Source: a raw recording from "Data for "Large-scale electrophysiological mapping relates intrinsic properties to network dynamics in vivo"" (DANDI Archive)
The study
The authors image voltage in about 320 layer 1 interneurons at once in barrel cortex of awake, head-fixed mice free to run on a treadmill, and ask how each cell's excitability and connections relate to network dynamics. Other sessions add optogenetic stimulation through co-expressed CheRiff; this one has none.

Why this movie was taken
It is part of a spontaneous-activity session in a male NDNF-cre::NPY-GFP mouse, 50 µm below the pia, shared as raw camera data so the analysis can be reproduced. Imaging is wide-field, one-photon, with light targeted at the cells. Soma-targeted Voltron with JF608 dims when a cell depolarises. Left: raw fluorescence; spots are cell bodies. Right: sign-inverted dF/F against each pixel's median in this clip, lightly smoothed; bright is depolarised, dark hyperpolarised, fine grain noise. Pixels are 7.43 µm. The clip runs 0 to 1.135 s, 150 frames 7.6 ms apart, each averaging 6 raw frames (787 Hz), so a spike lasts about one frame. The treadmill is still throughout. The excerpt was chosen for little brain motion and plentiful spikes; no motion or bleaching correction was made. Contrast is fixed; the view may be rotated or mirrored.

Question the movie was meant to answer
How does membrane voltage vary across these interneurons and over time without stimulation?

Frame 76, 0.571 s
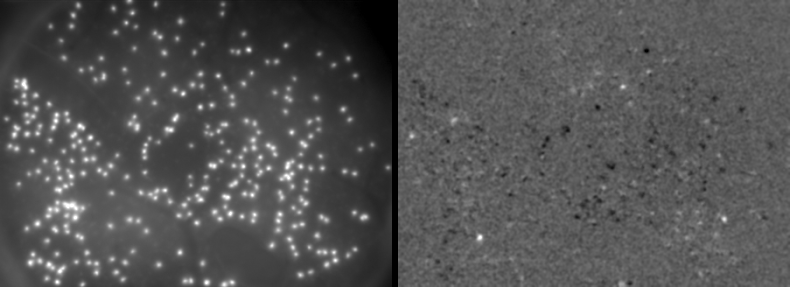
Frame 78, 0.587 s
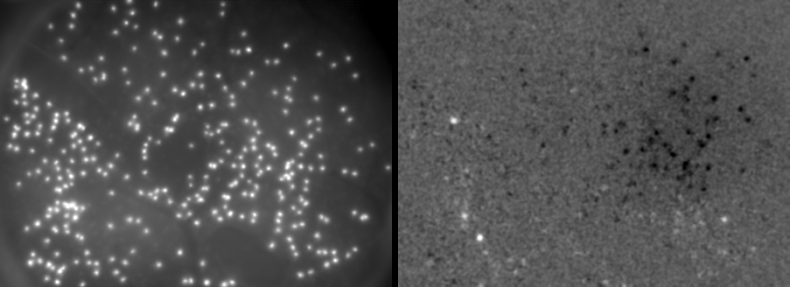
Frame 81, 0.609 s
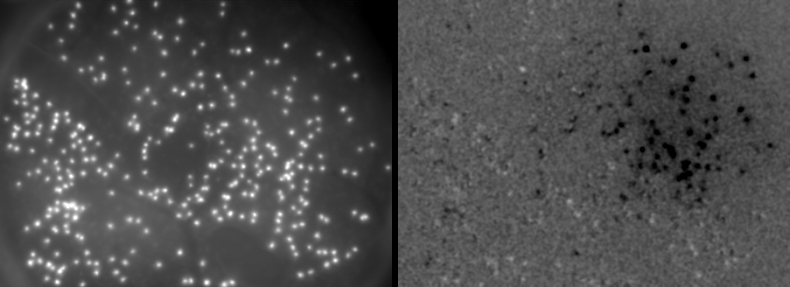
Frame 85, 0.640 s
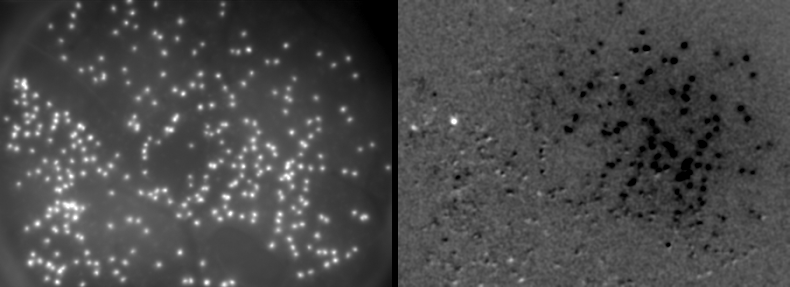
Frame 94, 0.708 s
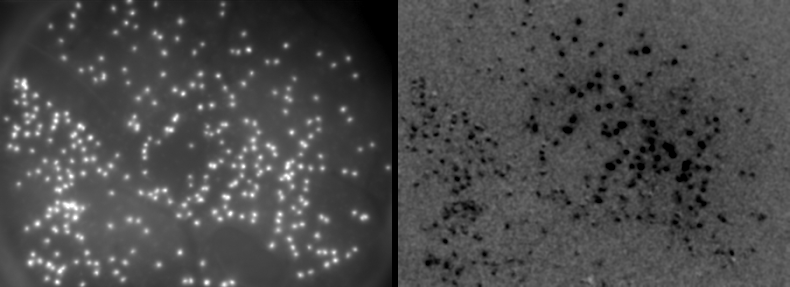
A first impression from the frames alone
The lull's trailing edge crosses the field faster than its leading edge, so the lull shortens as it travels. Seen: right-side cells start to sink at about 0.571 s and left cells at about 0.69 s, a lag of roughly 100 ms. The right-central cells release from 0.716 s, but the left follows only about 20 ms later and the lower left about 45 ms later. The left-side lull is therefore much briefer than the right-side one. The notes call this a lagged wave, but a wave of fixed shape would keep the same lag at onset and offset. Inference: onset and offset are separate processes, for example a slowly spreading loss of drive or growing inhibition, ended by a faster and more global excitatory or arousal input.

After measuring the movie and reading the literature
A spreading lull that ends nearly all together
In one brief quieting of surface inhibitory neurons in a resting mouse, cells went quiet one area after another over about a tenth of a second, yet most of the field recovered almost together and the left side about 45 ms later.

This rests on one lull in one mouse, and the cause of either edge is untested. No field, thalamic, pupil or whisking signal and no other movie were available. Two smaller lulls in the clip with both edges visible do not show the pattern (0 of 2).

In that lull the timing difference is real. Right-side cells (87) reach half depth at 590 ms and left-side cells (90) at 686 ms, a lag of 96 ms; they recover at 723 and 768 ms, a lag of 45 ms. The difference is 51 ms, interval 43-58, and holds at three depths and for nine of nine baseline choices. A delayed, shrunken copy of the right waveform in left-cell noise gives near-equal lags, so the small left amplitude does not create it. Motion, bleaching and clipping do not either. Scattered light is present, but subtracting it leaves the effect. Averaging six frames blurs both edges alike. The excerpt was chosen for calm and spikes, so how common this is remains unknown.

The reader's picture of one lull with a faster trailing edge needs changing. Outside the left, the fall is gradual: patch onsets have an interquartile range of about 590-669 ms. The rise is nearly shared: 720-727 ms, with 17 of 24 patches inside a 20 ms window, 4 earlier, including the upper right, and 3 later. Cells that joined late leave with the rest. The left is different. All 10 patches drop late, and the group drop is abrupt; 7 of 10 recover late and 3 recover with the right. Among single cells clear enough to time, 22 of 28 on the left recover after 740 ms against 3 of 79 on the right; 62 left cells were too weak to time.

The left may therefore be a separate event at about 685 ms that middle cells share weakly. The reader named this as a refutation, and it is not excluded (about 40%). A fixed-shape wave is rejected. Separate causes for fall and rise are reasonable but inferred, and a global ending input is contradicted by the late left.

The record does not mention this and the paper was not found. Human sleep recordings already report hyperpolarising waves slower than depolarising ones, though both far faster than here (PMC3281874). A review holds that entry into Down may be the most synchronous step (PMC4712264), the reverse of this lull. What is left as new is one cell-resolved example in awake layer 1. Mapping every large lull in the full session is the deciding test.

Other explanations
1. The left dip is an independent event, or a second hyperpolarisation at about 685 ms that middle cells share. For: 10 of 10 left patches drop within about 677-700 ms; middle cells deepen again by 0.23 [0.06,0.41]. Against: intermediate onsets join the two sides. About 40%. It overlaps with the best explanation and would make the left/right comparison uninformative about a wave. No test available here separates them; many large lulls are needed.

2. Fixed-shape travelling wave. It predicts equal lags; the control returns near-equal lags and the data give 96 against 45 ms. Under 3%.

3. Threshold or amplitude bias. Each group was measured relative to its own depth at three levels; control bias at most about 14 ms. About 3%.

4. Scattered light. Annulus signals on the left start at about 620 ms, before the cells, so scatter is real; after subtraction the effect remains. In the annulus itself the asymmetry is weak or absent at 25% depth (-5 ms) and 18 ms at half depth. About 3%.

5. Motion, bleaching, lamp change, clipping. Shifts under 0.025 px; the event is spatially ordered and reverses in 150 ms; the clipped dF/F panel was not used. Under 2%.

6. Averaging or excerpting. Six-frame averaging limits timing to 7.6 ms and blurs both edges alike, so it cannot make a 51 ms difference. Choosing a calm, spike-rich 1.1 s could make this lull unrepresentative, but not create it.

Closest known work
Nearest: PMC3281874 (opened at passages), intracranial human sleep slow waves. Hyperpolarisation and depolarisation are treated as separate travelling waves, with hyperpolarisation slower (0.5 against 1.0 m/s; by a second method 1.0 against 1.3 m/s). Same: the fall spreads more slowly than the rise. Differs: human sleep, field potentials, centimetre scale, many waves, speeds well over 20 times faster than the roughly 18 mm/s here. Left as new: one example in awake mouse layer 1 NDNF cells at cell resolution.

PMC4712264 (opened at passages), review: the transition to Down may be the most synchronous event. This lull is the reverse.

PMC3704866 (opened), anaesthetised rat V1: Up onset and offset have different layer sequences. Differs: laminar, anaesthesia.

PMC5401891 (opened at passages), mouse voltage-imaged slow waves; the passages read gave no separate down-edge speed.

Abstracts only: PMC5444901 (interneurons control both transitions), PMC10015011 and PMC8632658 (voltage waves in mouse cortex).

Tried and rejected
Timing from the dF/F panel: it clips at 0.9% brightening.
Annulus as a timing signal: light spreads from the right.
Derivative cross-correlation: similar for lull 4 (onset 91-99, offset 46-53 ms) but unreliable for small lulls (84 and -8 ms for lull-3 offset), so half-crossings were used.
A plane velocity for offset (about 42 mm/s): a left/right step has smaller median error (5.5-8.3 against 8.3-10.9 ms), but RMS error is mixed and the plane wins in 2 of 4 clusterings, one narrowly not decisive, so a pure step is not proven. For onset the plane wins on RMS in 4 of 4, though the step has the smaller median error in 1 of 4.
Without annulus subtraction the 25%-depth difference is loose, 50 ms [7,59].
Spikes on the left were too few to time (0-6 per 38 ms).

